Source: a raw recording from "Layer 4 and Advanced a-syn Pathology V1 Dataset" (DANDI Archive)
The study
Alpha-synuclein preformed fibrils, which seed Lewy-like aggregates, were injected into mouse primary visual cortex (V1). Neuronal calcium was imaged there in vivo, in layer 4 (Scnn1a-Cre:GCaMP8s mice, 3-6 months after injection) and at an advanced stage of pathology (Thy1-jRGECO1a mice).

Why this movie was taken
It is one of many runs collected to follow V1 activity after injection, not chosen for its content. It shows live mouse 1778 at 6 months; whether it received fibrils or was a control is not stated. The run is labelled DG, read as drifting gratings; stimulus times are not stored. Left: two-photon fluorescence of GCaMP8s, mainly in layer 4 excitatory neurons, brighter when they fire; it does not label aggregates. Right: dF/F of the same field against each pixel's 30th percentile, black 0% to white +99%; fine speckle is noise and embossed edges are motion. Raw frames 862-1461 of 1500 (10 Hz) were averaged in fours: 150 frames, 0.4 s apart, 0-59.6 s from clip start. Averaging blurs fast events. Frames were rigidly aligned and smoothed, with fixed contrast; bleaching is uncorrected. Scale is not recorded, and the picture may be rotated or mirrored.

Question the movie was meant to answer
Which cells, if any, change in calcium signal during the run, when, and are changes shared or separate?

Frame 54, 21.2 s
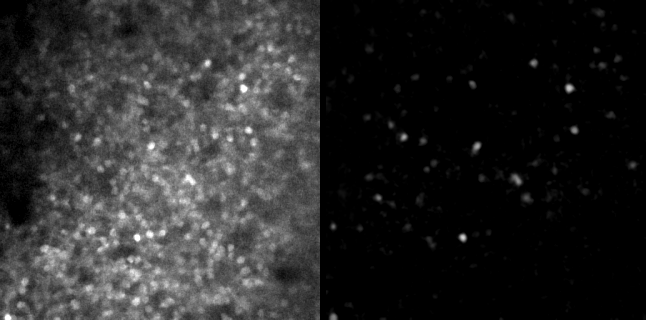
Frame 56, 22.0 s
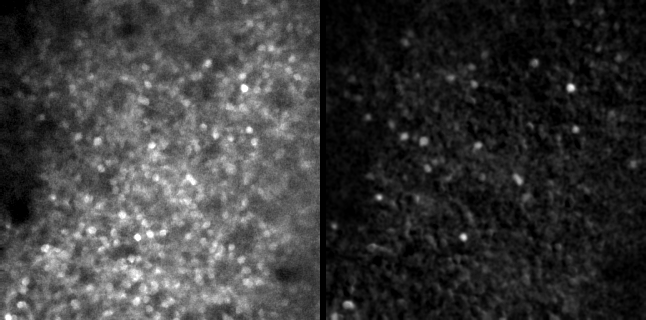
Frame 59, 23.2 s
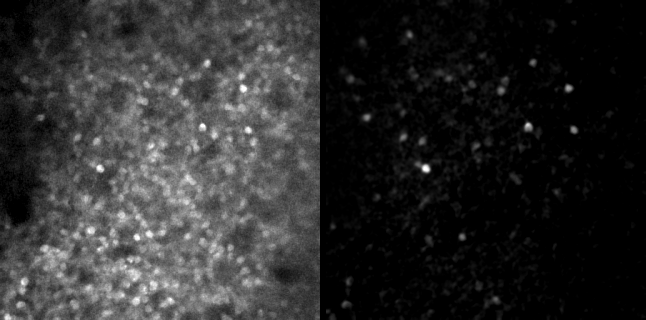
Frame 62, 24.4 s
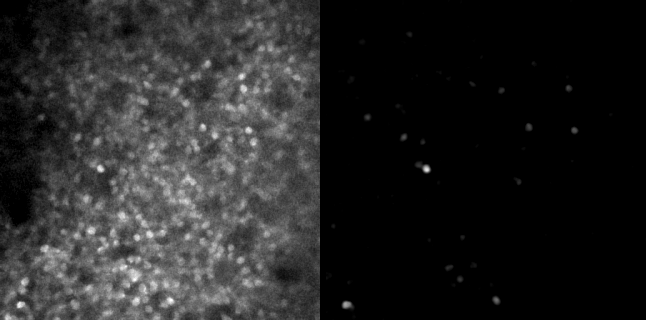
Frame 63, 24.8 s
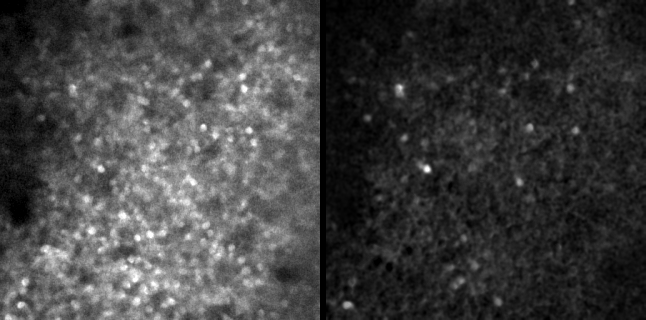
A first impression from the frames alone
Members of the stable 17-22 s group are active together again at 52.4-54.4 s. Frames: the lower-central cell strong at 15-22 s occupies the same place as the lower-central cell at 45.6-53.2 s. At 18.4-22.0 s and again at 52.4-53.2 s it is accompanied by a left-of-centre soma at a matching position. A central soma matches within small motion, and a right-hand soma matches at 53.2-54.4 s. A weak spot at 52.4 s lies where the elongated profile was. The upper-right soma, prominent the first time, is not comparably prominent the second time. Inference: part of an ensemble may be reactivated about 32 s later, which the notes describe only as separate cells. Dense labelling makes some false matches possible, and the right-hand soma also stays weakly elevated well after 22 s, so it is the weakest evidence.

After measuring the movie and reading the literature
Some visual cortex cells brighten together again later
Nine of 25 neurons that brightened together in a mouse's visual cortex were bright together again half a minute later, and the eight members that could be followed in a second recording of the same spot tended to rise and fall together there, as ordinary shared drive to a group of visual neurons would give.

The first reader saw that several neurons bright at 17-22 s were bright together again at 52-54 s. The pixels bear this out. Crops show the same somata among the same neighbours, with residual motion of half a pixel or less. At least four of the five named cells are above half their first level for nine consecutive frames, 51.6-54.8 s, and in no other frame after 30 s; all five coincide in only two frames. The reader's cautions also hold: only the lower-right half of the elongated profile returns, and the upper-right soma about half way. Beside the central cell, a different neuron that was silent the first time is now as bright.

Those five were chosen for returning, so the whole first-period set is the fairer test: 9 of 25 cells are active again and 16 are not. Rate-matched sets give 2.3, but this weakens to p 0.10 when all surrounding signal is subtracted. Timing is staggered. It is a partial return.

The strongest support comes from a second run of the same field. Eight of the 25 lie in the overlap, and none was chosen from that run. Their mean correlation there is 0.39 against about 0.10 for matched sets, and seven of eight are up together at two of three peaks. The three that return in the main movie carry most of it; the other five alone are not significant (p 0.11). Such grouping is commonplace: nine of twelve seed windows yield sets that hold together in the second run.

The tests that would settle the cause cannot be run: stimulus times, behaviour and injection status are not stored. The spontaneous run from 4 months overlaps coarsely, but cells cannot be matched reliably, and the set showed no excess correlation there (0.27 against 0.27).

Slow focal movement is the rival I take most seriously. Tissue structure drifts partly in step with the set, and removing five components of non-active pixels cuts the return from 0.150 to 0.053. Yet no neighbour within 28 px changed as much as any of the five cells in either period, and non-active tissue does not specifically return to its first-period state. A contribution remains possible.

Shared visual or behavioural drive is therefore inferred, at about 70%. Recurring co-active groups in mouse visual cortex are established (PMC8376248). I regard this as an ordinary case, seen once in one mouse, with no evidence of a link to fibrils.

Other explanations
1. Slow focal (z) movement, about 15% as the main cause. For: non-active tissue drifts, and its likeness to the first period tracks the set (r 0.72 here, 0.51 in the second run) (shared slow timing contributes). Removing five components of non-active pixels cuts the set's return here from 0.150 to 0.053 (other cells 0.028 to 0.001), and its correlation in the second run from 0.39 to 0.22; up to three components change little. Those pixels may also hold real neuropil signal. Against: each of the five named cells changed more than every neighbour within 28 px, in both periods (0 of 8-13 neighbours reached it); neighbour medians were 0.02-0.11, except 0.22 around B in the first period. The change at 52-54 s resembles that at 17-22 s less in non-active pixels (r 0.13, below 0.39 at 45-50 s) than in active ones (0.39). The second run's three events resemble the first-period tissue change at r 0.24, -0.09 and 0.14.
2. Chance overlap among slowly active cells, about 10%. For: the full-set result fades with full neuropil subtraction, the five were picked afterwards, there is one return, and a search over all windows found no recurrence above shifted traces in any movie. Against: rate-matched nulls and the second run.
3. Neuropil or global brightness, about 4%. Against: five-cell and cross-run results survive full subtraction and mean removal.
4. Wrong cell matching, about 1%; true only for the extra neighbour beside the central cell.
5. Fibril pathology: untestable, injection status not stated.
Processing: averaging four raw frames blurs timing below 0.4 s but cannot make a return 30 s later. The 30th-percentile baseline only shifts each trace. Rigid alignment leaves z movement uncorrected (rival 1). The 60 s excerpt limits the count to one return and prevents a test against the rest of the run. Display clipping flattens A and C1.

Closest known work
Nearest: PMC8376248 (opened in passages): layer 2/3 of awake mouse visual cortex, spontaneous and grating-evoked; co-active groups recur within and across sessions, with about 68% of neurons in stable groups kept over weeks. Same: a co-active set recurs with partial membership. Differs: layer 2/3, known stimulus times, many repeats, no fibrils. Left as new here: only the setting (layer 4 line, fibril study), with one return in one mouse.
PMC8643497 (opened in passages): striatal fibrils, somatosensory cortex; pair correlations raised during whisking, not at rest. Differs: area, known controls, no recurrence of a set.
PMC4338011 (opened in passages): layer 2/3 of V1; correlated spontaneous activity rises under isoflurane. Differs: dye, no recurrence test found in the passages, no fibrils.
PMC11015011 (not opened; search abstract): ensembles of activated and inactivated visual cortex neurons during stimulation.

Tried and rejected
The strongest recurrence over all pairs of windows, against whole-trace shifts, was above the null in no movie (main 3.75 against a mean of 11.6); I did not show that this test detects the known return, so it has little weight, but it went against the reading. The set's pair correlation after 25 s in the main movie (0.37) does not depend on the return: it is 0.40 with that period left out, so it largely reflects shared decay from the first event and I do not use it as evidence. A fixed raw-time match between runs was rejected: at 103-108 s raw the set is strong in the main run and low in the second. A strict 4 s lock here was not significant. A check's registration of the 4-month run (r 0.21) was superseded by checks: same area, cells not reliably matched. In a check the line marked E2 measured the other half of the profile; a check measures E2 itself. A check failed on a script error and was rerun as a check.

